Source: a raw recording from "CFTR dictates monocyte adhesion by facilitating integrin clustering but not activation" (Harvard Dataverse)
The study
The authors ask how CFTR, the channel mutated in cystic fibrosis, affects monocyte adhesion through integrins. Flow-chamber recordings were made on three experiment days, with or without the chemokine CCL2 and with 0, 10 or 50 µM CFTR inhibitor.

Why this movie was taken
It is one of many fields collected to compare these conditions. Here monocytes (source not recorded for this assay) have CCL2 and 50 µM CFTR inhibitor (compound and timing not recorded); no addition during the movie is recorded. The paper describes a chamber coated with P-selectin and ICAM-1. Single panel, transmitted light with DIC-like relief; nothing is fluorescently labelled, so integrins cannot be seen. Dark bands at top and bottom appear to be the channel walls. Flow is taken to run right to left (inferred, not recorded); shear stress and time since perfusion began are unknown. There are 30 raw frames, 0.1 s apart (rate inferred), 0 to 2.9 s, 512 x 512 pixels at about 0.97 µm per pixel (inferred). Contrast is fixed, without registration or shading correction. 'Adherence' names the assay, not each cell's behaviour. Such a short clip cannot show long-term adhesion, and cell density differs between fields.

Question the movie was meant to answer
Under flow, with CCL2 and CFTR inhibitor, how does each monocyte in the field behave, and does any cell's position or motion change during the clip?

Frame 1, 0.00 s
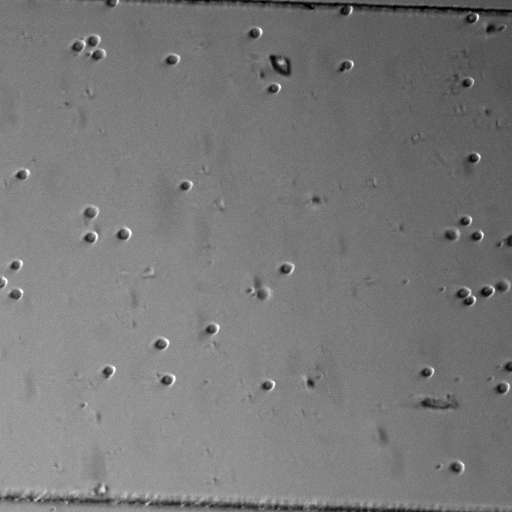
Monocytes here are perfused over a floor described as carrying P-selectin and ICAM-1, a minimal stand-in for inflamed vessel wall. In general, PSGL-1 on the monocyte forms brief bonds with P-selectin that slow the cell into rolling. CCL2, acting through CCR2, can then trigger inside-out signalling that extends β2 integrins such as LFA-1 and gathers them into clusters, so that they grip ICAM-1 and arrest the cell against shear. CFTR conducts chloride and bicarbonate; the experiment asks whether blocking it weakens this integrin step while selectin capture remains possible. Monocytes lacking CFTR are reported to activate their integrins normally but cluster them poorly (PMC13685610). With both CCL2 and inhibitor present, behaviour in this field alone cannot separate their effects.

Now, roughly three dozen monocytes lie scattered between the channel walls, singly or in small groups. Most are compact and round, about 12–14 µm across, with crisp relief, consistent with cells at or near the coated floor. None is obviously flattened or spread, so they have probably not begun crawling. A few look broader and softer, including one in the group near the upstream side; they may sit higher in the fluid or differ in shape or condition. Two faint long streaks, one beside each wall, are probably unattached cells smeared by the flow. For the crisp cells, a single frame cannot tell arrest from rolling or slow drift; displacement along the presumed flow will.

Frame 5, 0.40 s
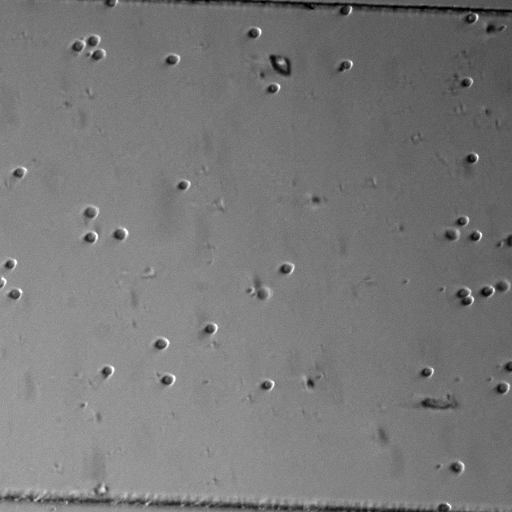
One monocyte is captured from free flow. At 0.00 s it was a streak along the lower wall at the upstream edge, so it was travelling at 0.4 mm/s or more. At 0.10 s it is a pale image with a short trail behind it, and by 0.20 s it is crisp and nearly still. Such a fast stop fits PSGL-1 catching P-selectin, though one clip cannot name the bond.

The other monocytes separate into held and slowly translocating cells. Many do not move measurably, including the trio near the upper wall, the broader members of the upstream group, and a stationary pair downstream. Others shift downstream by about 1–5 µm in 0.4 s, roughly 2–14 µm/s, supporting the inferred flow direction. One moves about 3.5 µm toward the stationary pair, while a cell near the downstream edge also slips slightly sideways.

Such slow travel fits rolling on P-selectin, with bonds forming at the front and breaking at the rear, and is far slower than the captured cell's approach. Rotation is not resolved. The held cells could be gripping ICAM-1 through activated integrin, pausing on selectin bonds, or stuck nonspecifically. The broader, softer cells also stay fixed, so floating higher in the stream now looks unlikely.

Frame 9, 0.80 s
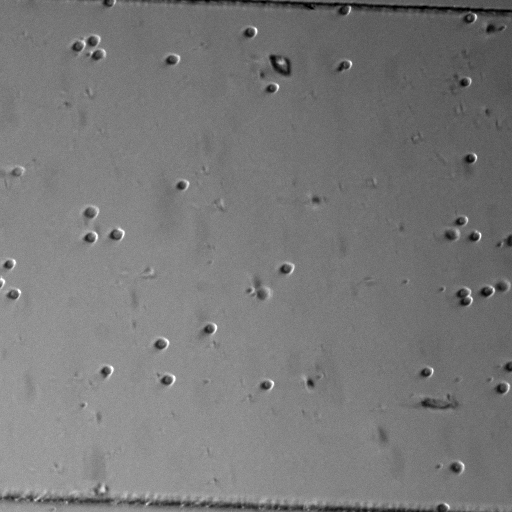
One monocyte near the downstream edge is probably breaking loose from the floor. It creeps only 1–2 µm and keeps crisp relief through 0.70 s, then abruptly pales at 0.80 s, with a faint streak just downstream. If it left partway through the exposure, the camera would record part of its image in place and smear the rest. That would fit shear breaking its load-bearing bonds faster than new ones formed. A focus change or recording artefact remains possible until the next frame.

Unattached cells meanwhile pass as faint streaks: one crosses mid-channel at nearly 4 mm/s, and another runs beside the lower wall at about 1.6 mm/s. Neither is caught, so the bound cells are held back several hundredfold or more.

Elsewhere, most moving cells advance about 1–2 µm in 0.4 s, while the fastest-rolling, near the upper wall, covers almost 4 µm, about 10 µm/s. The cell nearing the stationary downstream pair covers about 3.5 µm, 3 µm of it by 0.60 s, then drops to 2–3 µm/s, perhaps as more selectin bonds engage. The pair, the upper-wall trio and the broad cells remain held. No clear rolling-to-arrest transition is visible, and integrin involvement stays unresolved.

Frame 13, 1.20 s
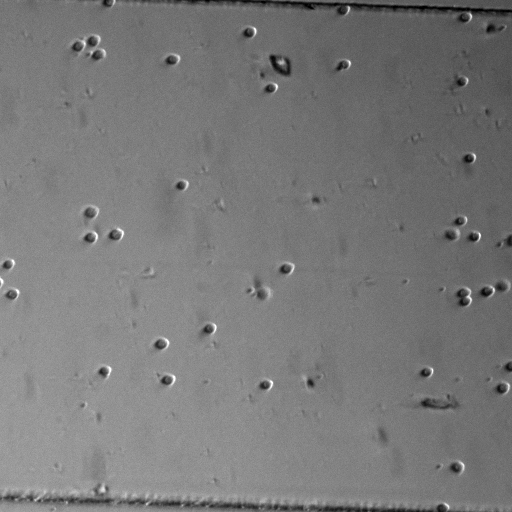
The monocyte near the downstream edge releases, but it does not immediately wash away. By 0.90 s it sits about 17 µm farther downstream with crisp relief, then moves only 1–2 µm by 1.00 s. This fits the selectin bonds failing together and new ones catching the cell a little over one diameter on. A fast slip with residual tethers is also possible. At 1.10 s only a faint remnant remains at the field edge, and by 1.20 s the cell has gone, probably after a second release. Two unattached cells streak past between 1.10 and 1.20 s at about 3–4 mm/s, so the slip was far shorter than free flow would have carried it.

The cell behind the stationary downstream pair now covers only 0.8 µm, after about 3.5 µm in each of the two earlier intervals. It is still well short of contact, so collision is not the brake. More bonds or strengthening integrin grip could explain this, but it is still creeping and has not arrested. A different upper-wall cell, farther upstream than the earlier fast one, advances about 5 µm, of which 3.5 µm comes between 0.90 and 1.00 s, in keeping with stepwise bond turnover. The upper-wall trio of held cells and the broad cells stay fixed.

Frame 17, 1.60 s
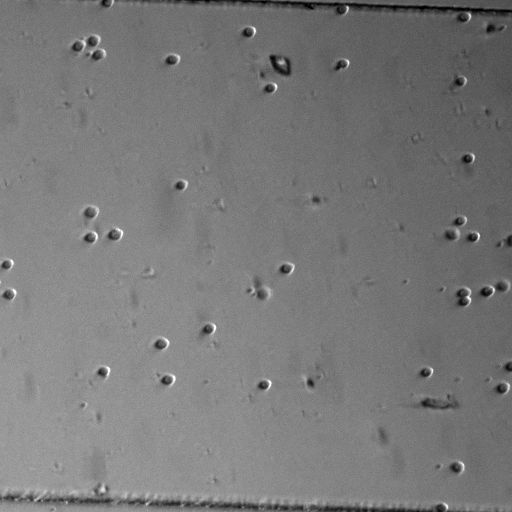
No monocyte visibly breaks free in this interval; the moving cells keep rolling or creeping, mostly at 0.5–1.5 µm in 0.4 s. The fastest, a cell near the downstream edge, advances about 3 µm in small steps, while its neighbour slides out of view gradually. That neighbour is being carried past the edge of the field, so its disappearance is not evidence of release, unlike the abrupt slip seen earlier.

The cells along the upper wall now move no more than about 2 µm, so the earlier pace of 4–5 µm there was not sustained. Fluctuating speed is expected when only a few selectin bonds carry a cell, because each break or new bond matters. In the upstream group, a roller beside a held, broader cell almost pauses, moving only about 0.4 µm.

The monocyte approaching the stationary pair moves 0.8 µm, the same 2 µm/s as in the interval before. That is small but real, since held cells show no such drift, so it is creeping rather than arrested. Slow selectin rolling, a lengthening membrane tether or weak integrin bonds would look the same. The pair, the upper-wall trio and the broad cells stay held.

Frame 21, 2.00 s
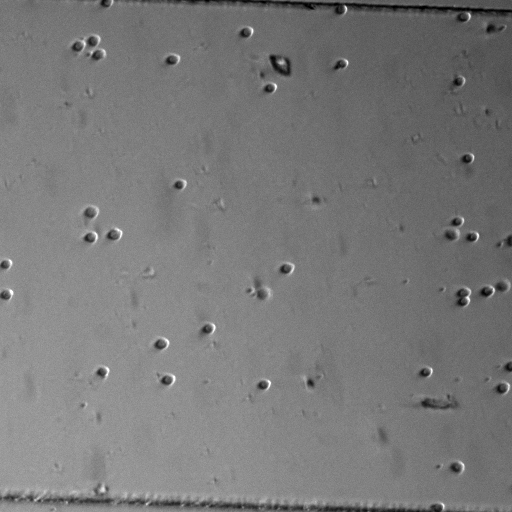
The rolling population keeps moving in small steps, and no monocyte abruptly releases. The cell captured at the lower wall is now among the fastest, advancing about 3 µm in 0.4 s (8 µm/s), nearly all of it by 1.80 s. Its earlier near-standstill was therefore a pause rather than firm arrest. In channels generally, flow is slowest beside the walls, so its speed more likely reflects few or weak bonds, perhaps from patchy coating, than stronger shear.

The monocyte near the downstream edge also covers about 3 µm, quite evenly. In the upstream group, one cell slips about 3 µm past its held, broader neighbour after its near-pause there, so being close to a held cell is not enough to stop it for long.

The cell behind the stationary pair creeps another 0.8 µm at an unchanged 2 µm/s, which fits slow rolling rather than arrest. The pair, the upper-wall trio and the broad cells stay held; whether integrins hold them remains unknown.

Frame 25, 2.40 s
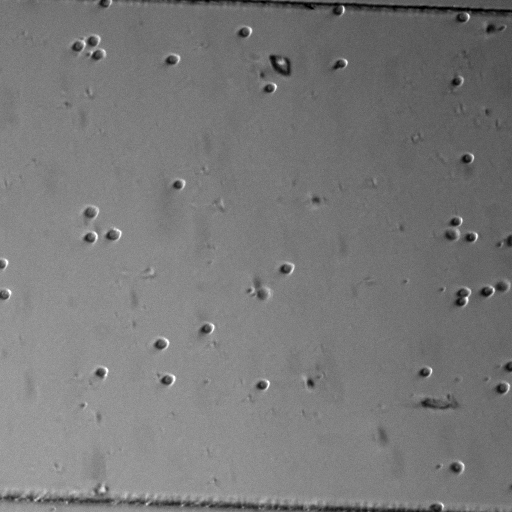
The monocytes stay bound in the same two states, and the rolling cells keep much the same pace, as expected when a few selectin bonds turn over against steady drag. Most movers advance about 1–2 µm in 0.4 s, and none abruptly releases. The cell at the lower wall drops from about 3 µm to 1 µm or less, so its last advance was a brief slip, probably between bond failure and renewed tethering. The fastest is now the other cell at the downstream edge, which moves about 4 µm, speeding up toward the end of the interval as it starts to leave the field. The edge cell that led before slows to about 2 µm.

In a touching pair upstream, one monocyte slips about 1.5 µm while its partner stays put. The two are therefore held separately by the floor, and contact does not lock them together. The cell behind the stationary downstream pair creeps another 1 µm or so, still more like slow rolling than arrest. The downstream pair, upper-wall trio and broad cells remain fixed; integrin grip, long selectin pauses or nonspecific sticking could each explain this.

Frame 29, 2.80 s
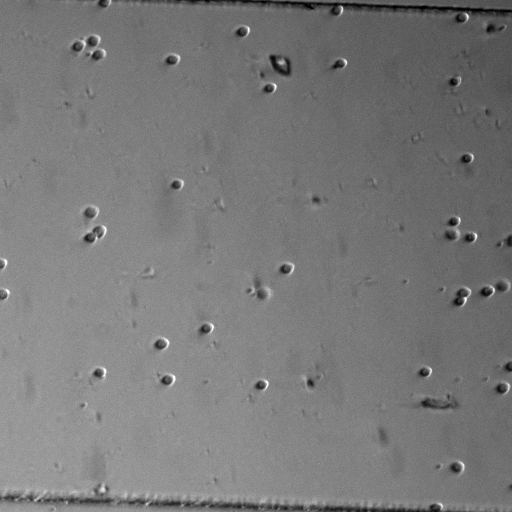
The monocyte that had been creeping toward the stationary downstream pair abruptly slips about 14 µm and lodges against one member, showing that its slow creep was not secure attachment. It barely moves through 2.50 s, then at 2.60 s appears as two pale images about 9 µm apart, as if it jumped partway through one exposure. Its remaining travel is mostly done by 2.70 s. Probably its last load-bearing selectin bonds failed together and shear drove it at roughly 90 µm/s or more, against about 2 µm/s before. In neutrophils rolling on P-selectin, the breaking of a loaded membrane tether produces just such a forward jump (PMC4928115); no tether is resolved here. If integrins were engaged, their grip was too weak or brief to hold it.

It also shifts about 3 µm sideways around the partner, then nearly stops. The partner may be blocking it, or new bonds with the floor or the partner may have caught it. The partner does not budge on contact, so its own attachment is strong.

The other rolling cells advance only about 1–2.5 µm, while the upper-wall trio and the broad cells stay held.

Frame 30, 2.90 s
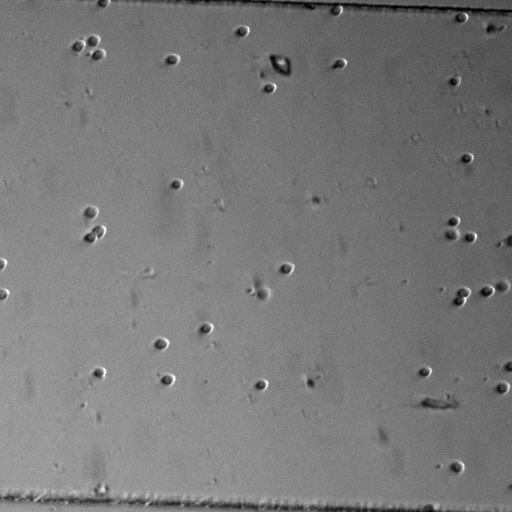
The monocyte at the lower wall slips again, probably because its few remaining selectin bonds fail faster than new ones form. It moves roughly 6–7 µm downstream in 0.1 s (about 65 µm/s), after advancing only 1 µm or so per 0.4 s in recent intervals. It also looks fainter, either because the wall's shadow now covers more of it or because it was still moving during the exposure. Since the clip ends here, whether it is caught again or washes away is unknown.

The monocyte that lodged against the downstream pair stays in place, with no more than about 0.3 µm of movement. That fits recapture or mechanical blocking by its partner, but 0.1 s is too short to call it integrin-mediated arrest.

The other monocytes shift less than about 1 µm. Over 2.9 s the field shows held cells, slow rollers, occasional abrupt slips and one capture from free flow, of this same lower-wall cell, which never became stable arrest. Without matched fields, none of this can be assigned to CFTR inhibition.

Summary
In this assay, monocytes on a P-selectin and ICAM-1 floor can roll on brief selectin bonds, while chemokine-activated integrins can grip ICAM-1 and arrest them. From 0.00 to 2.90 s, a little under half of these cells stay fixed, including the upper-wall trio and the broad, soft cells. Most of the others creep downstream, typically 5–13 µm in all (about 2–4 µm/s), in uneven steps that fit selectin bonds forming and breaking under drag. A few unattached cells streak past at about 1.6–4 mm/s, several hundredfold faster or more.

One cell is captured: it streams in along the lower wall and stops between 0.00 and 0.20 s. Three cells slip abruptly. One near the downstream edge pales at 0.80 s, sits about 17 µm farther on at 0.90 s and has left by 1.20 s. A second slows at about 0.60 s behind a stationary pair, creeps at 2 µm/s for nearly 2 s, then jumps about 14 µm between 2.50 and 2.80 s and lodges against that pair. The captured lower-wall cell slips about 6–7 µm between 2.80 and 2.90 s. Probably too few bonds remained to carry the load.

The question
The movie answers the question partly. It shows clearly which monocytes stay put and which move: comparing 0.00 with 2.90 s separates held cells from slow rollers, and the frames at 0.00–0.20, 0.80–0.90, 2.60–2.80 and 2.90 s show abrupt changes. Neither the captured cell nor the slowed cell arrested. The cell lodged at 2.80–2.90 s may be caught or merely blocked.

Held cells were already still when recording began, so their capture is unseen, and integrin grip, selectin pauses and nonspecific sticking remain possible. A vehicle field from the same day, without CCL2 or inhibitor, also has held cells, slow rollers and an abrupt detachment, so none of these behaviours by itself marks CCL2 or CFTR inhibition. Stability beyond 2.9 s is untested, and single fields cannot show what either treatment did.

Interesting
Touching or adjacent monocytes behave differently: one creeps past a fixed neighbour in the upstream pair. Since both probably feel similar flow, adhesion may vary between cells or across patches of coating. I am confident of the difference, not its cause. Mapping the coating by immunostaining and tracking successive cells over the same spots would separate these.

Many held cells look slightly broader than rollers, by about 1 µm among isolated cells. They may be starting to flatten, or be a larger or damaged subset. Confidence is low, because the size ranges overlap and the cell that jumped at 2.60 s was also fairly large. Measuring area against speed, with a viability dye and side-view or interference imaging, would test this.

Two slips covered about one cell diameter, though a neighbour may have cut one short. Membrane tethers or rapid rebonding could limit such slips; in neutrophils on P-selectin, tethers are 2–30 µm long and a break makes the cell jump (PMC4928115). Confidence is low with two cases. Imaging at millisecond intervals with a membrane dye, with and without P-selectin blockade, could reveal tethers and their dependence on selectin.

